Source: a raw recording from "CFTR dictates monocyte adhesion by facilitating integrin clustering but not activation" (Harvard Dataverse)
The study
The authors ask how CFTR, the channel mutated in cystic fibrosis, affects monocyte adhesion and the integrins involved. These flow-chamber recordings compare monocytes with or without the chemokine CCL2 and with 0, 10 or 50 uM CFTR inhibitor, over three experiment days.

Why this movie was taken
It is one of many fields in that comparison, not chosen for what it shows. Cells had 50 uM inhibitor (compound and timing not recorded) and no CCL2 (inferred from the folder label). Their source is not recorded here; other folders use human blood monocytes. The paper describes a chamber coated with P-selectin and ICAM-1. Single panel, transmitted light with DIC-like relief; nothing is labelled, so integrins cannot be seen. A dark band at the top or bottom edge appears to be the channel wall. About 0.97 um per pixel (inferred), field about 500 um wide. 200 frames, 0.3 s apart, 0 to 59.7 s: every third raw frame, without registration or shading correction. Shear stress and time since flow began are unknown. "Rolling" names the assay, not each cell's behaviour.

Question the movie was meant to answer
How do monocytes treated with CFTR inhibitor, without CCL2, behave on the coated surface under flow?

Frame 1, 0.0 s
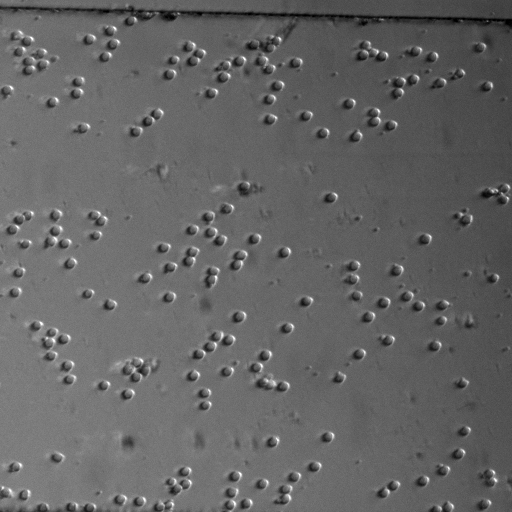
These cells, presumably monocytes, meet a stand-in for inflamed vessel wall, a chamber floor described as coated with P-selectin and ICAM-1. In other work, PSGL-1 on monocyte microvilli forms fast, short-lived bonds with P-selectin, so flow rolls the cell as bonds break behind and form ahead. Firm arrest usually needs β2 integrins such as LFA-1 to switch to a high-affinity state and grip ICAM-1. CCL2, acting through CCR2, can trigger that switch, and earlier studies of cystic fibrosis monocytes reported that it is impaired. With CFTR inhibited and no CCL2 added, this field probes the baseline: selectin tethering plus whatever integrin activity exists without the added chemokine.

Well over a hundred cells already lie at the surface, nearly all round, about 10–12 µm across and in similar focus, without the flattened edges of spreading cells. Many sit singly, others in pairs, short chains and small clusters. The groups could reflect captured cells helping to catch others, but clumping before capture or uneven coating would look similar. Roundness fits either rolling or recent arrest, and some cells may merely have settled. One frame cannot separate these; each cell's displacement over the coming seconds will.

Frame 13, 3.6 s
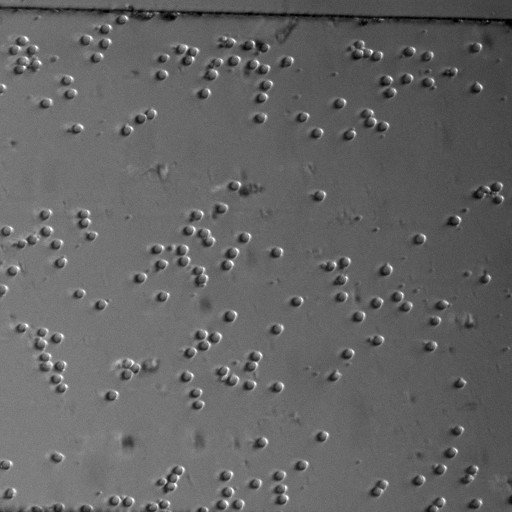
Most of these cells are rolling: single cells and groups creep the same way, mostly about 3–12 µm in 3.6 s (roughly 1–4 µm/s), while surface debris stays put, ruling out stage drift. This weakens the earlier option that many had firmly arrested or merely settled. Such slow, unequal speeds suggest adhesive braking, probably repeated PSGL-1–P-selectin bond turnover, with any ICAM-1 binding too weak or brief to stop most cells. A few cells barely move, including a solitary one near the lower wall, so local bond number or integrin activity may differ.

Braking is also uneven in time. One cell beside the lower-left group lurches forward around 2 s and covers about 40 µm overall, as expected if several bonds fail before others form. By 0.9 s, a newcomer appears just downstream of a rolling cell in the centre-right group, then slows to rolling; by 1.8 s another sits between two rollers of the lower-left chain. Both fit secondary capture, though direct capture from flow is possible. Without an uninhibited control, none of this can be assigned to CFTR.

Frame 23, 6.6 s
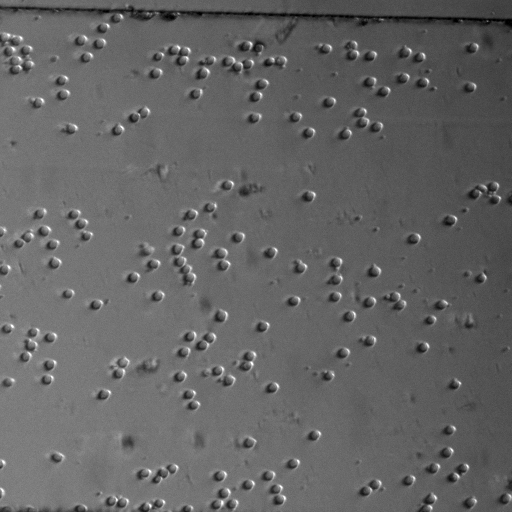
Rolling continues, with most cells advancing about 3–11 µm in 3 s, but this interval shows more clearly how easily their braking gives way. One cell leaves the cluster near the upper wall, jumps roughly 30 µm ahead by about 5.1 s, then slows sharply without leaving the surface. That probably reflects several bonds failing and new ones forming before flow carries it off. The lowest cell of the lower-left chain instead keeps moving fast, about 50 µm in total (roughly 17 µm/s), while staying in focus, so weak or sparse tethers probably still hold it near the floor.

Another cell in that chain, the one caught about 2 s earlier, breaks away: it slips downstream from 3.9 s, blurs at 4.5 s and is gone by 4.8 s, as expected when a cell lifts off and rejoins the stream. So capture here is reversible, a hold can last only seconds, and groups come apart.

The solitary cell near the lower wall has not moved for 3 s. It may be integrin-arrested, but staying round, it could also be stuck nonspecifically.

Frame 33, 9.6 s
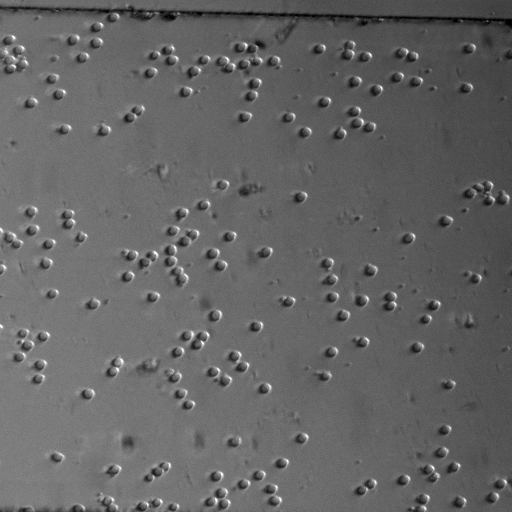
Capture from the stream continues alongside release, so this population is exchanging cells with the flow. A blurred cell beside the centre-left group comes into focus by about 6.9 s, then slows from roughly 14 to 3 µm/s as it begins rolling. By 8.4 s another newcomer sits beside the same group, again fitting secondary capture. Meanwhile, a cell upstream of the group, near the centre, lifts off: it rolls in focus until 7.8 s, is a faint blur at 8.1 s and is gone by 8.4 s.

Most cells still advance 3–11 µm. One in the group beside the lower wall creeps, then jumps over 20 µm between 8.4 and 8.7 s and slows sharply, again suggesting tether failure and rebinding. Near the centre, a small particle on a cell shifts across it to its downstream side, as true rotation would produce, though flow could drag it there.

The solitary cell near the lower wall remains still and round. None of the rolling cells clearly converts to lasting arrest here.

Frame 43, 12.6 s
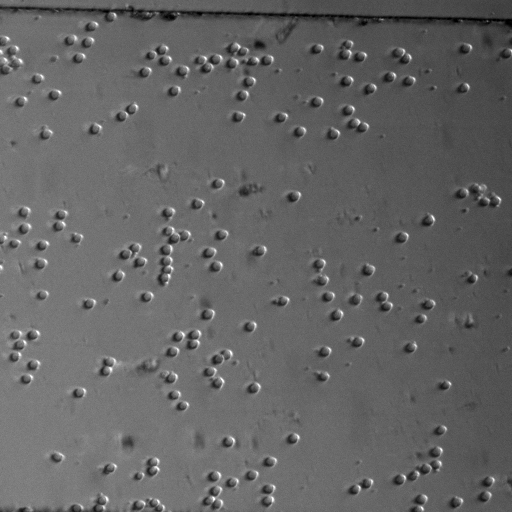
Unequal rolling is now reshaping the groups, adding a route the first note did not list: faster rollers catching up with slower ones. In the centre-left group, the two downstream-lagging cells at the end of a chain advance about 10 and 17 µm while the slower cells beside them cover only 4–5 µm. The end cell makes nearly half its run in the first 0.6 s, then slows, leaving a compact row across the flow. Cell–cell bonds, perhaps L-selectin with PSGL-1, could hold such rows, but crowding, altered local flow or chance are also possible. In the adjacent cluster, a trailing cell passes its neighbour and shifts sideways as it nears the next, so contact does not always lock cells together.

Bond failure and rebinding also recur: a cell in the group below appears to jump about 17 µm past a neighbour between 10.5 and 11.1 s, then slows to roughly 2 µm/s.

Most cells still advance 4–11 µm, and the solitary cell near the lower wall stays still. A few others move only about 2 µm, which is slow rolling rather than proven arrest.

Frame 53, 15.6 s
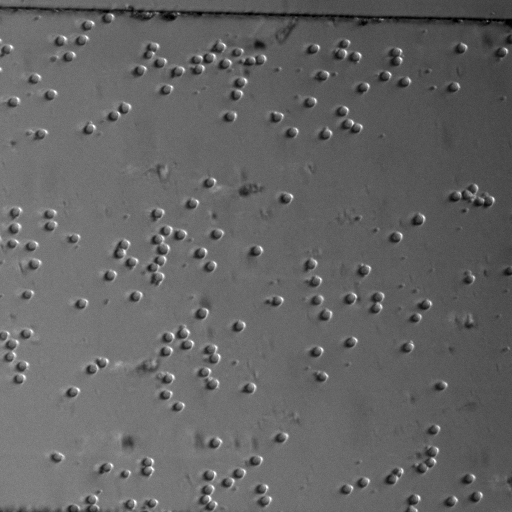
Rolling continues, but the groups come apart as readily as they form, because each cell seems to answer to its own tethers. The compact row in the centre-left group, intact until about 14.1 s, buckles as two of its members slip downstream by roughly 13 and 17 µm, while several neighbours advance only 3–6 µm. This weakens the earlier idea of strong cell–cell bonds within that row, though weak or brief ones remain possible.

Pairs show the same independence. In one downstream of that region, one partner lurches about 6 µm in the first 0.6 s (around 10 µm/s), then slows to about 3 µm/s, leaving the pair staggered. Elsewhere a trailing cell draws level with its slower partner between 14.1 and 14.7 s, then edges ahead. Such brief bursts probably reflect floor bonds failing and reforming, although contact or local flow could contribute.

Most cells advance 4–11 µm. A few move only about 2 µm, and the solitary cell near the lower wall remains still and round, so lasting arrest is still not spreading through the population.

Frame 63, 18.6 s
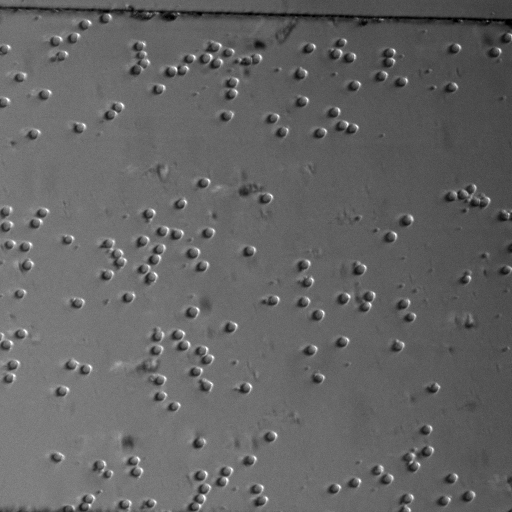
Cells keep rolling at their own pace, and pairs now exchange places. Beside the debris patch in the lower left, a trailing cell gains on its slower partner at about 4 µm/s, draws nearly level by 18.0 s, then lurches roughly 20 µm past it by 18.6 s; the partner covers only about 6 µm in the whole interval. The front cell of a centre-left trio similarly jumps about 10 µm in the same last 0.6 s while its neighbour barely advances. Floor tethers failing together could explain both bursts. In the pair, a brief cell–cell bond letting go, or faster flow once the cell cleared its partner, would look alike.

Catching up also still builds groups: near the upper wall, two faster rollers gain on slower ones, lining four cells across the flow by 18.6 s.

Most cells advance 4–11 µm. The solitary cell near the lower wall stays still and round, so rolling without lasting arrest remains the dominant state.

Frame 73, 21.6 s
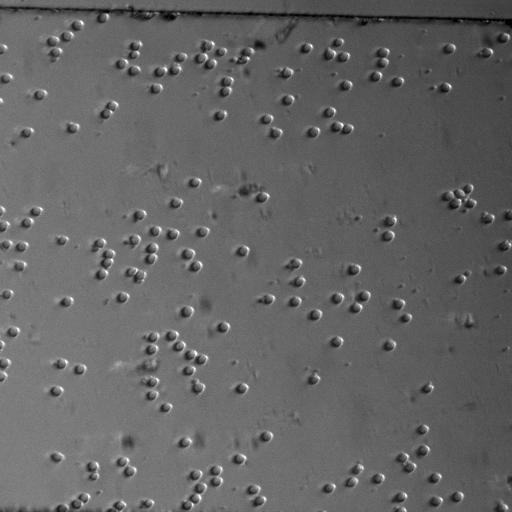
Rolling remains the dominant state, but firm hold is still absent: near the centre, a single cell that was in focus at 19.2 s is gone by 19.5 s, with none reappearing nearby downstream. It probably lost its last tethers and rejoined the flow.

Differences in rolling speed keep taking groups apart and rebuilding them. The four cells lined up near the upper wall stay together until about 20.7 s, then one slips through and ends about 12 µm ahead, again arguing against strong cell–cell bonds. In the right-hand cluster, two trailing cells advance roughly 19 and 13 µm while the leading three cover only about 3 µm, packing the group together. Just downstream of that cluster, a cell moving at about 5 µm/s draws level with a partner moving below 1 µm/s. Their different tether numbers or bond lifetimes could explain this gap.

Most cells advance 4–9 µm; the solitary cell near the lower wall stays still and round.

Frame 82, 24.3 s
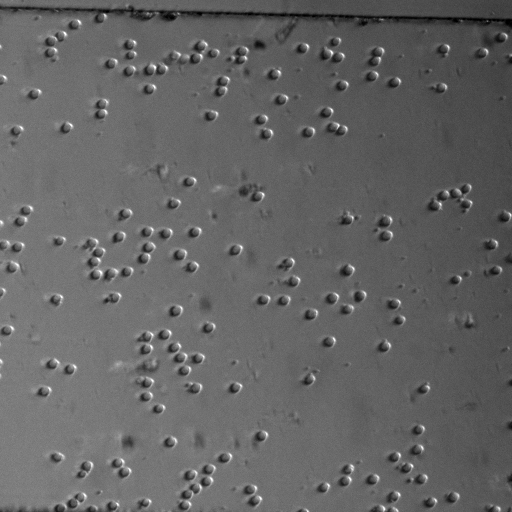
Rolling continues without added arrest, and the same cells can be caught, released and recaptured. A cell just upstream of the right-hand cluster blurs at 22.5 s and is gone by 22.8 s, exactly when a new one appears beside the slow pair downstream of that cluster, level with it across the flow. The newcomer lingers beside the pair, leaves it, travels nearly 30 µm by 24.0 s, then brakes. It is probably the lost cell, retethered after about 100 µm in the stream, though a fresh arrival would look alike. Either way, contact with the pair could have aided capture but did not hold it.

The packed right-hand cluster reopens as one cell slips about 19 µm ahead, mostly between 22.8 and 23.4 s, while the others advance roughly 2–5 µm. At about 23.1 s, a trailing centre-left cell lurches about 20 µm past its partner, then slows against the next chain. Such stops fit new floor bonds, though contact may help.

Most cells advance 4–8 µm, a few about 14 µm; the solitary cell near the lower wall stays still and round.

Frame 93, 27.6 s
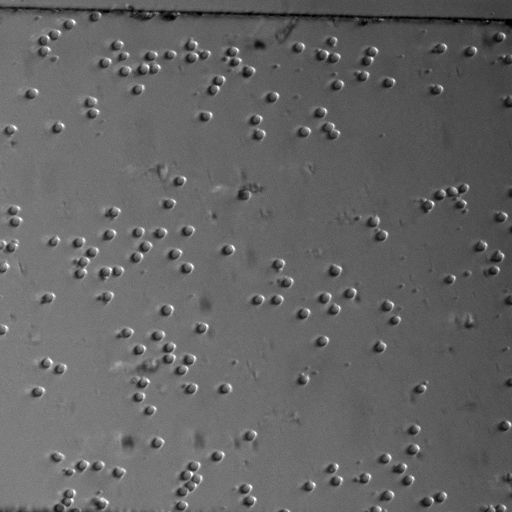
Release and rebinding continue together, and one cell shows that braking does not need a neighbour. The trailing upper cell of the group below the centre-left chain runs about 15 µm by 25.8 s (roughly 10 µm/s), then slows to under 3 µm/s in open space. New floor bonds probably stop it; contact is an unlikely explanation here.

Recapture can also be brief: the cell that had left the slow right-hand pair and braked just downstream of it is gone by 24.9 s, with no clear reappearance nearby, so it probably detached about 2 s after being caught. Near the upper wall, two touching rollers blur at 24.3 s and are sharp again, still together, more than 10 µm ahead by 24.6 s. They had been rolling there already, so this fits two neighbours slipping at once and rebinding, not new capture.

Unequal speeds still split groups: the leading cell of a centre-left row advances about 15 µm and the next two only 6–9 µm. The solitary cell near the lower wall stays still and round; lasting arrest has not visibly spread.

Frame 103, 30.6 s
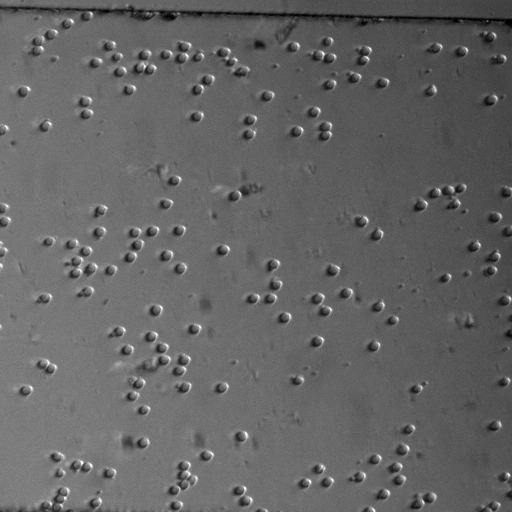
Rolling continues with little exchange: most cells advance about 4–10 µm, and none clearly detaches from or joins the interior groups in these 3 s. Release is therefore sporadic; the prevailing state is bond turnover that slows cells without stopping them.

Below the centre-left group, one cell speeds up, slips about 8 µm between 28.2 and 28.5 s, then slows to roughly 3 µm/s. Floor tethers probably failed and reformed, but a fixed speck is exposed just behind it, so release from a surface irregularity is an alternative. Another cell, near the centre, runs about 10 µm by 28.2 s, then brakes to around 4 µm/s in open space, fitting new floor bonds without a neighbour's help.

Unequal rolling still swaps partners: one cell of a centre-left pair advances about 14 µm, against 6–7 µm for its partner, and closes on the chain ahead. The solitary cell near the lower wall stays still and round, and lasting arrest has not spread.

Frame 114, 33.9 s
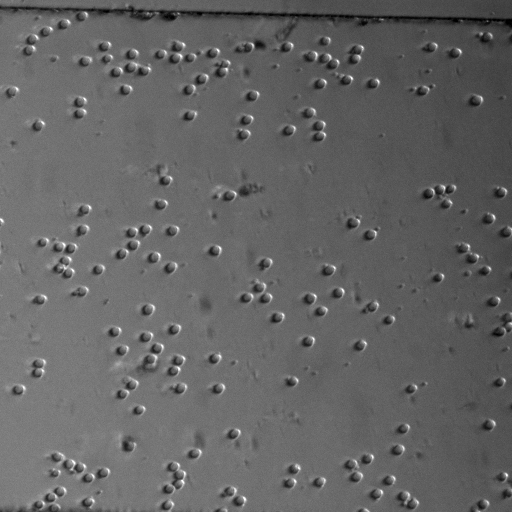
Direct capture from flow shows clearly here. At 32.4 s a newcomer appears just upstream of the group below the centre-left chain, with its nearest captured neighbour some 28 µm off to the side and none closer than about 35 µm downstream, then slows to roughly 4–5 µm/s. Selectin tethering to the floor is the likely cause, so secondary capture need not explain every arrival, although the cell appears beside a fixed speck that might have helped.

Release also continues: the leading cell of the right-hand cluster is gone by 32.7 s, without a clear reappearance downstream.

In the centre-left chain, a trailing cell slips between two neighbours at nearly 20 µm/s from 31.2 to 32.4 s, then slows almost to their pace just ahead of them. New floor bonds probably brake it, though contact could contribute.

Most cells advance 4–10 µm. Rollers now reach the solitary cell near the lower wall, which remains still and round.

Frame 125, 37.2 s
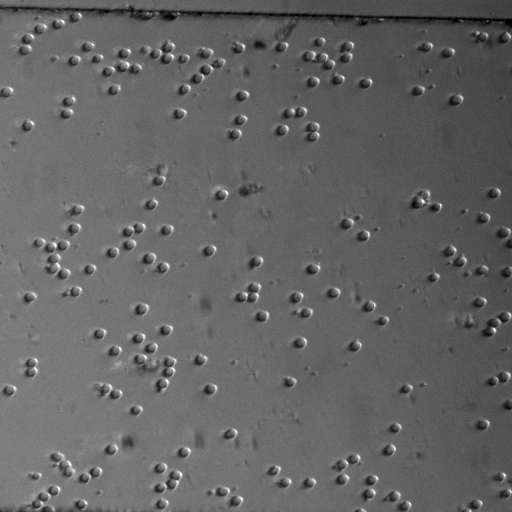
Rolling continues as unequal bond failure and rebinding, with new cells still being caught. In the lower-left pair, the trailing cell slips past its partner between 34.2 and 34.5 s, covering about 16 µm in that single step (at least 50 µm/s), then slows to about 3 µm/s; the partner advances only about 7 µm in the whole interval. Several floor tethers probably failed together before others formed. Near the lower wall, another cell creeps until 35.1 s, runs about 13 µm by 36.0 s, then brakes with no neighbour in contact, again favouring new floor bonds.

Near the upper wall, a newcomer appears against a roller by 35.4 s, fitting secondary capture. It does not settle to the rollers' pace but slides ahead past the next cell, about 22 µm by 37.2 s (roughly 12 µm/s), so its hold looks weak.

Most cells advance 4–11 µm. The still cell near the lower wall remains round, and one roller now almost touches it after advancing only about 4 µm while another closes behind. Contact may be slowing them, but naturally slow rolling would look similar; neither has clearly arrested.

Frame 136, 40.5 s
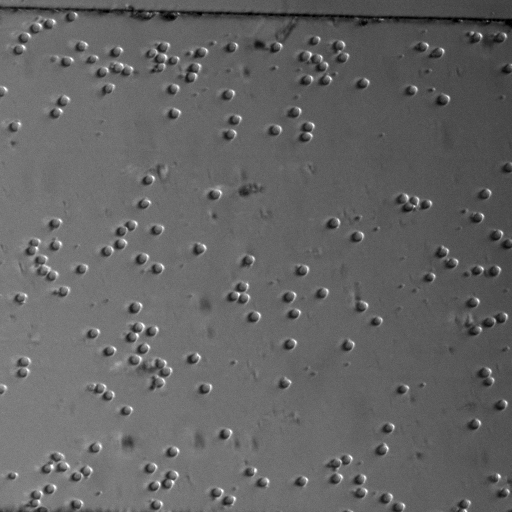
Rolling continues, with capture and release both active. By 37.5 s a newcomer appears among rollers in the group below the centre-left chain, almost touching one, then rolls at about 3 µm/s. That fits secondary capture, but direct floor tethering remains possible so close to neighbours.

Holds fail elsewhere. The weakly held newcomer near the upper wall blurs at 37.5 s and is gone by 37.8 s. In the centre-left group, two rollers draw together until 39.9 s; the upper one blurs at 40.2 s and is gone by 40.5 s while its partner rolls on, so proximity did not secure it. The leading cell of a pair near the top centre is also lost, without clear reappearance. A chain near the upper wall loses one of its three cells between 38.4 and 38.7 s as another appears within the next group, about 47 µm downstream: perhaps the same cell retethered, perhaps a fresh arrival.

The still cell near the lower wall stays round. One of the rollers that had reached it is now downstream of it, so contact did not impose lasting arrest. Most cells advance 5–11 µm.

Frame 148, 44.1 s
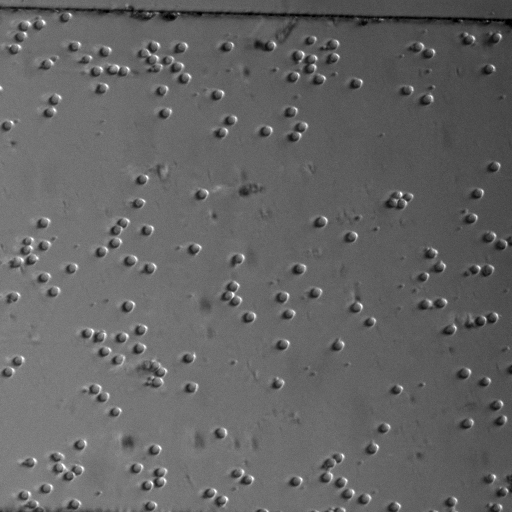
Rolling continues, and one arrival coincides with a neighbour's tethers failing. On the right, a cell rolls slowly (about 3 µm/s) until 43.5 s; by 44.1 s it has apparently moved at least 20 µm and a newcomer lies in line with it, roughly 15 µm apart. The incoming cell may have jostled it loose, but coincident bond failure or two fresh captures would look similar.

In the left chain, one cell slips past its neighbour, covering about 18 µm by 41.1 s, then slows to roughly 3 µm/s with nothing just ahead of it, favouring new floor bonds. In the group below, another cell bursts about 16 µm between 42.3 and 42.9 s, then closes on a slower roller. Nearby, cells over the debris patch advance only 2–4 µm, so irregular surface may add drag.

The right-hand chain of four packs into a compact cluster by 42.9 s. The still cell near the lower wall stays round; the roller that had passed it moves farther away. Most cells advance 5–12 µm.

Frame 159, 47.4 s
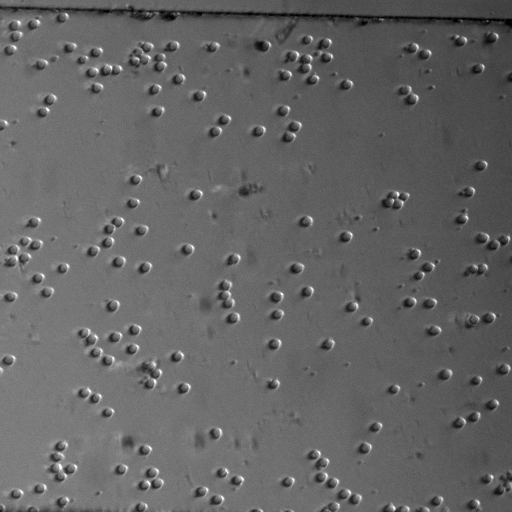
Rolling continues, and the still cell near the lower wall now has a cluster packed around it without itself moving. One cell upstream creeps until 45.6 s, runs about 12 µm by 46.2 s (roughly 20 µm/s), then slows to about 2–3 µm/s almost touching the still cell, while others behind it close the gap. Here a fixed neighbour could help brake rollers, but new floor bonds would look the same. The roller that had earlier passed it is gone by 45.3 s, probably detached, so meeting an immobile cell did not secure its hold.

The compact right-hand cluster keeps its arrangement, its four cells each advancing about 4 µm. This leaves room for cell–cell cohesion there, although similarly slow floor tethers would also keep them together. Elsewhere, a centre-left roller gains about 15 µm to join the end of a chain of three slower cells.

Most cells advance 4–11 µm, several 14–19 µm; lasting arrest has not visibly spread.

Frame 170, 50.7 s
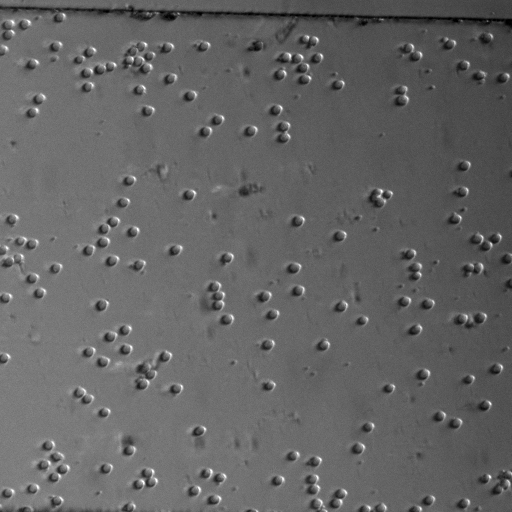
Rolling continues, but adhesion can also fail in two touching cells at once. In the lower-left group, the rearmost of two upper cells closes on its partner by 49.2 s, and both are gone by 49.5 s without clear reappearance downstream. Linked cells may have peeled off together when shared floor tethers gave way; a knock from a passing cell or coincident failures would look similar.

The compact right-hand cluster speeds up as a unit, its four cells each advancing about 13–18 µm with only a slight reshuffle. Moving together despite this change in speed strengthens the case for cell–cell cohesion there, although not for the rows that came apart.

The still cell near the lower wall stays round as its cluster loosens: one neighbour slips about 7 µm past it between 48.6 and 49.2 s, then slows to roughly 2–3 µm/s. On the lower right, a trailing roller overtakes its partner, covering about 34 µm against 3 µm. Lasting arrest has not visibly spread.

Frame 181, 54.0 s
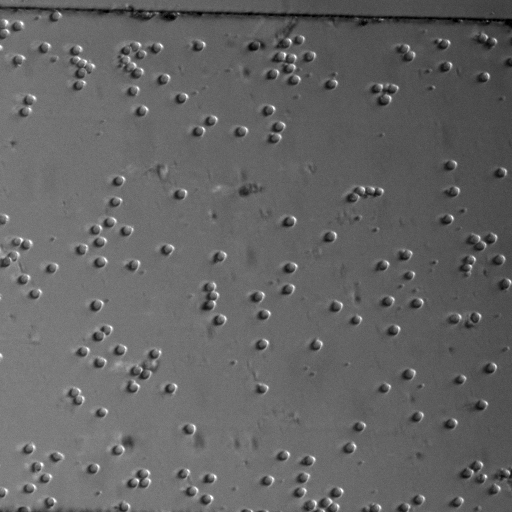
Rolling continues, and the right-hand cluster shows that contact between cells need not be rigid. Its four cells open from a compact group into a bent line along the flow by 53.4 s; the lower cell advances about 26 µm, the rearmost about 8 µm, yet neighbours stay in contact. Flexible cell–cell bonds would let cells pivot around one another this way, supporting earlier hints of cohesion, though unequal floor tethers alone remain possible.

Just downstream of centre-right, the middle cell of a trio leaps about 20 µm between 50.7 and 51.0 s (nearly 70 µm/s), then slows to roughly 3 µm/s in open space while its partners cover only 5–6 µm. Failed floor tethers followed within a fraction of a second by new ones probably explain it.

By 54.0 s a newcomer lies just downstream of the pair near the upper right, fitting secondary capture, but its hold is untested. Most cells advance 5–11 µm; the still cell near the lower wall has not moved, and lasting arrest has not visibly spread.

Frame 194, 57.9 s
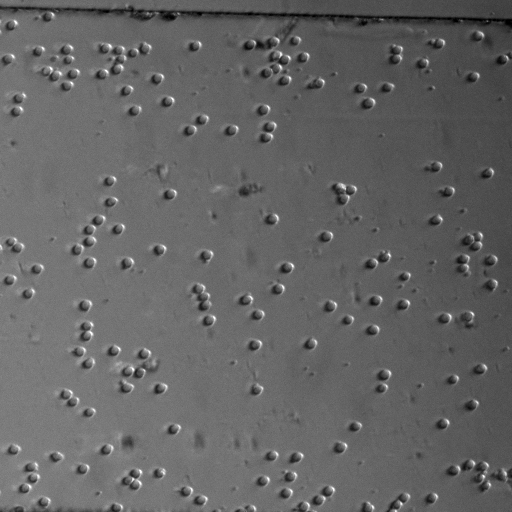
Rolling persists to nearly the end of the recording, and touching cells show how groups reshape without separating. In the lower-left group, a diagonal pair turns across the flow between 56.7 and 57.3 s: the trailing cell swings alongside its partner while their centres stay about 10 µm apart. The right-hand cluster likewise folds from a bent line into a compact clump, its rear advancing about 27 µm and its lower front cell about 10 µm. Flexible cell–cell bonds would allow this pivoting, though simple contact plus unequal floor tethers could too.

Capture and release meet in one group. Near the upper right, two newcomers join a single roller by 55.8 s, fitting secondary capture; both are still beside it at 57.6 s and both are gone by 57.9 s, with a faint streak downstream that may be one being carried off. Their holds lasted about 2 s, and losing both together fits shared or coupled tethers, or a knock. A single cell on the lower right is also gone by 57.3 s.

Most cells advance 4–12 µm, while the still cell near the lower wall has not moved. Selectin-like rolling without spreading arrest is therefore the behaviour here; CFTR's contribution needs the uninhibited comparison.

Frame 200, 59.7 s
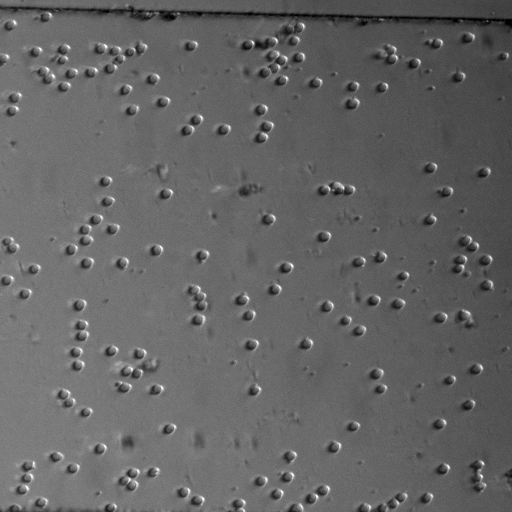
Rolling continues to the end, and two groups show that touching a neighbour can either go with holding on or precede release. In the cluster that has just folded, now centre-right, the lower cell swings round to the downstream end, travelling about 18 µm while its neighbours advance only 2–3 µm, yet it stays in or near contact; flexible cell–cell bonds or its own floor tethers could restrain it. In the clump nearer the right edge, one cell moves past its neighbour to the front by 58.8 s, at roughly 20 µm/s, and is gone by 59.1 s, probably released when its last bonds failed.

Cells also still leave the stream: two appear near the upper wall by 58.2 s and then barely move. They lie on a fixed strand of debris, so snagging is as likely as selectin capture, and 1.5 s is too short to call arrest.

Most cells advance 2–7 µm, and the still cell near the lower wall has not moved. Over one minute, then, inhibitor-treated cells without CCL2 tether, roll and detach in this field, with no visible spread of lasting arrest; whether CFTR inhibition shapes this needs the untreated comparison.

